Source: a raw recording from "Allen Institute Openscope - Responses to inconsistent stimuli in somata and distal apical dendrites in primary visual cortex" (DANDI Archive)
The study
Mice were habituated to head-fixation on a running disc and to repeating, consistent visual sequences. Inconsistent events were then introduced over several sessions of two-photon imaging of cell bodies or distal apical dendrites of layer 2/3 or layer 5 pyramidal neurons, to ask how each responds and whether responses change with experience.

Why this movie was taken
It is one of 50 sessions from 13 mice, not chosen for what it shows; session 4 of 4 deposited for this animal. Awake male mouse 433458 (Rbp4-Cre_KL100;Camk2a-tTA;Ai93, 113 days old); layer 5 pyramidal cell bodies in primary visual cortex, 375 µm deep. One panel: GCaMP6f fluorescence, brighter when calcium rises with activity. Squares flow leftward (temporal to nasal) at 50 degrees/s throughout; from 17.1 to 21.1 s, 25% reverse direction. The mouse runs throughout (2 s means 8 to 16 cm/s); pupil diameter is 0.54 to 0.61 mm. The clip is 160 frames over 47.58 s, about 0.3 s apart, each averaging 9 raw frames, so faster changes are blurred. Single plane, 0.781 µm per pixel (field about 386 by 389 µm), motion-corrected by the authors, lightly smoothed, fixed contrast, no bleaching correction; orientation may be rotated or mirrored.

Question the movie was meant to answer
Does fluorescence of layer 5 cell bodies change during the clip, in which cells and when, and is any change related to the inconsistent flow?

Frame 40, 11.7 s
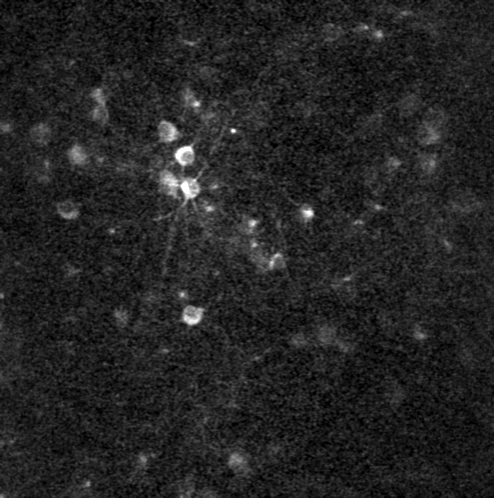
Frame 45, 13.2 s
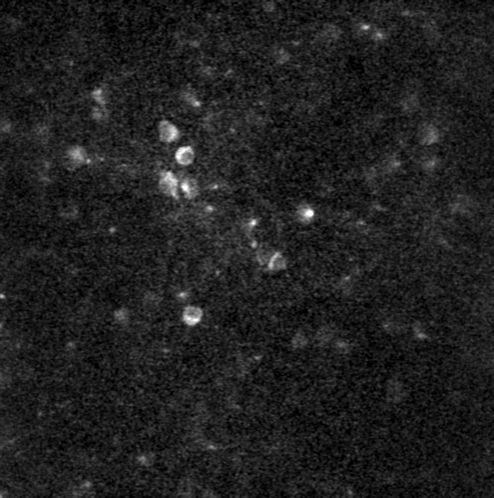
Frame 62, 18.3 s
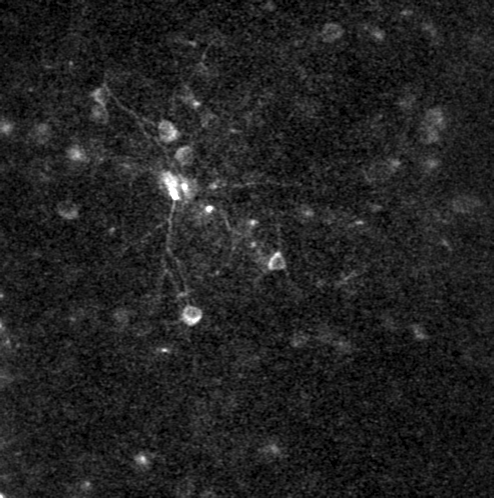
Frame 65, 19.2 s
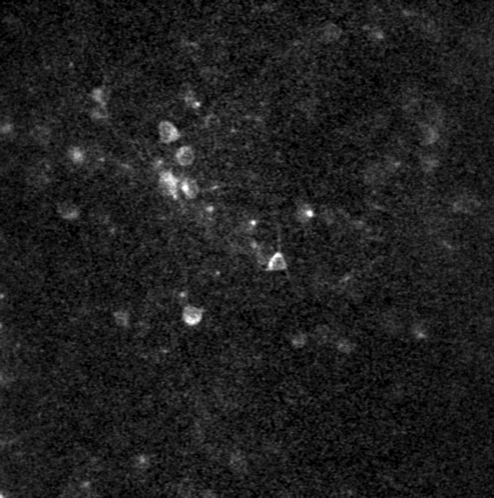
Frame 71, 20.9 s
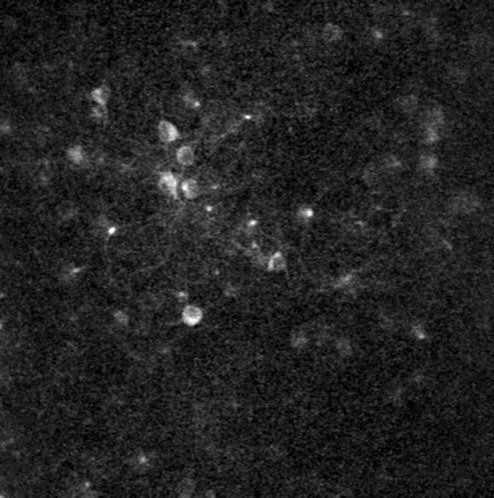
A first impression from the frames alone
Many separated structures light up together about 1 s before the reversal. Seen: in the 16.2 s sheet frame the edge cell has filled long processes and the spotted soma is a full bright disc. A soma near the opposite edge, a long curved corner process, two short segments and a punctum are also lit. My notes named only two of these. This may be a wider coincidence than the 31 s trio, and it comes under uniform flow. Inference: a shared drive such as a change in running, an eye movement or brain state could recruit dispersed layer 5 cells just before the reversal and contaminate a before/after comparison. Chance overlap of independent events remains possible.

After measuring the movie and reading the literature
Scattered cells flash together, but not exceptionally
About one second before part of a moving pattern reversed, several separate nerve cells and fibres in one mouse's visual cortex brightened within roughly half a second of each other, but equal or larger coincidences occur elsewhere in the same 48-second clip and nothing measured ties this one to the coming reversal.

What cannot be tested comes first. Running and eye position finer than 2 s, and the session's other reversals, are not in these files, so a brief shared trigger is neither shown nor excluded.

Seen. In one awake, running mouse, layer 5 was imaged during uniform leftward flow. At 15.9-16.5 s, before the partial reversal at 17.1 s, separated structures brightened. The edge cell, the spotted soma and a cell cut by the bottom-left corner rise at frame 54; the opposite-edge soma, corner process, two short segments and outermost punctum follow at frame 55. Stable tissue neither shifts nor changes brightness. The first reader's observation is right. Averaging nine raw frames can make onsets up to 0.3 s apart look simultaneous.

How many cells. Only 4 of 31 soma-like regions begin a transient in these three frames. The corner soma and corner process are probably one neuron; a single plane cuts a neuron into several pieces. The spotted soma and punctum flicker throughout.

Is it more than chance? By the first reader's own refutation test, no, for the clip as a whole. Seventeen onsets rank ninth of 158 triples; shifted traces reach that maximum in 29% of runs, 54% after merging, and always for somata. Sixteen stricter settings give 63-100%. Pointwise the first count is unusual (P = 0.005), but the moment was chosen for looking busy. Counting all structures, the clip as a whole is more clustered than independence predicts, even after the first merging. Somata alone are not (P = 0.12). Neurites of the same cells, or a weak shared drive, could explain that.

Is it tied to the reversal? Block lengths are random. Across five flow movies, the pre-reversal rate is 1.10 times the mean (P = 0.34). One session of the same mouse does have an excess (P = 0.019), within a running bout. In two sessions of this mouse more onsets accompany running, but in the present clip onset counts follow neither running nor pupil at 2 s resolution. The post-reversal count is larger than the pre-reversal one (21 vs 14), yet not robust to stricter merging, and it is one trial.

Recurrence. Seven hand-picked members co-activate at other times more than expected (P = 0.005), but systematic membership removes this (P = 0.22) and two other sessions disagree. I claim no ensemble.

Literature. The nearest paper opened tests coactive V1 ensembles against the same null; multi-branch layer 5 signals and locomotion effects are known. The dataset's analysis paper reports no significant layer 5 response to counter-flow onset.

Verdict: a real but ordinary coincidence; nothing new remains.

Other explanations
1. Brief shared drive (movement, arousal, eye movement), about 15%. The decisive test, alignment to 30-60 Hz running and eye position, cannot be run from these files. For: in rec_15962911 onsets rise from 0.93 to 4.0 per frame once the mouse runs; in rec_15962914 2 s onset counts follow running (rho 0.66, P 0.0004). These are two sessions of one mouse, and motion-induced brightness in them was not separately excluded. Against: in this clip the mouse runs throughout and 2 s onset counts follow neither running (rho -0.21, P 0.33) nor pupil (rho 0.19, P 0.36).
2. Anticipation of the reversal, <2%. Block lengths are randomised; pooled pre-reversal rate 1.10 times mean, P 0.34. Against my reading: rec_15962914 shows an excess before its reversal, P 0.019, confounded with running. All reversals of the session were not available.
3. Recurring ensemble of these members, about 4%. For: outside the event 3 or more of 7 hand-picked structures co-activate in 3 frames against 0.27 expected (P 0.005; frames 1, 38, 74), and in 2 frames against 0.29 (P 0.04) at the same positions in rec_15962914. Against: with systematic membership 2 vs 0.86, P 0.22; 0 frames in rec_15962911.
4. In-plane motion, focus change or frame fault, <2%.
5. Contamination of a before/after comparison: not shown. Merged onsets at f60-62, after the reversal, number 21 against 14 before (clip-wide P 0.0002), but the post-reversal peak falls to P 0.057-0.33 in stricter versions. One trial; no stimulus claim either way.

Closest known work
PMC8376248 (opened, passages), nearest: coactive ensembles in L2/3 of awake mouse V1, tested against circularly shifted rasters. Same: sparse coactivity, same null. Differs: layer 2/3, long recordings; here the coincidence does not pass the null clip-wide. Nothing is left as new.
PMC6974354 (opened, passages): V1 layer 5 neurons; calcium transients are shared across one cell's branches, and locomotion raises activity. Differs: sparsely labelled single neurons, apical tuft.
PMC11281783 (opened, passages): locomotion and cholinergic effects on layer 5 of mouse visual cortex. Differs: this clip has continuous running.
PMC10860604 (opened, passages): same dataset; averages aligned to counter-flow.

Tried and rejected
In-plane motion, focus and frame faults. Pre-reversal excess pooled over five flow movies. Link of onset counts to 2 s running or pupil in this clip. Recurrence of the members within the clip and in two other sessions of the same mouse (registered r 0.97 and 0.95): mixed. Threshold, spacing and window sweep: clip-wide chance range in 16 of 16.
Processing limits: each frame averages 9 raw frames, so onsets up to 0.3 s apart can appear simultaneous; this exaggerates synchrony but does not create signal. There is no depth projection, but a single plane cuts one neuron into separate pieces, which inflates the count. The 48 s excerpt contains one reversal and limits the null. Two neurites that light once each cannot be told apart from two cells.

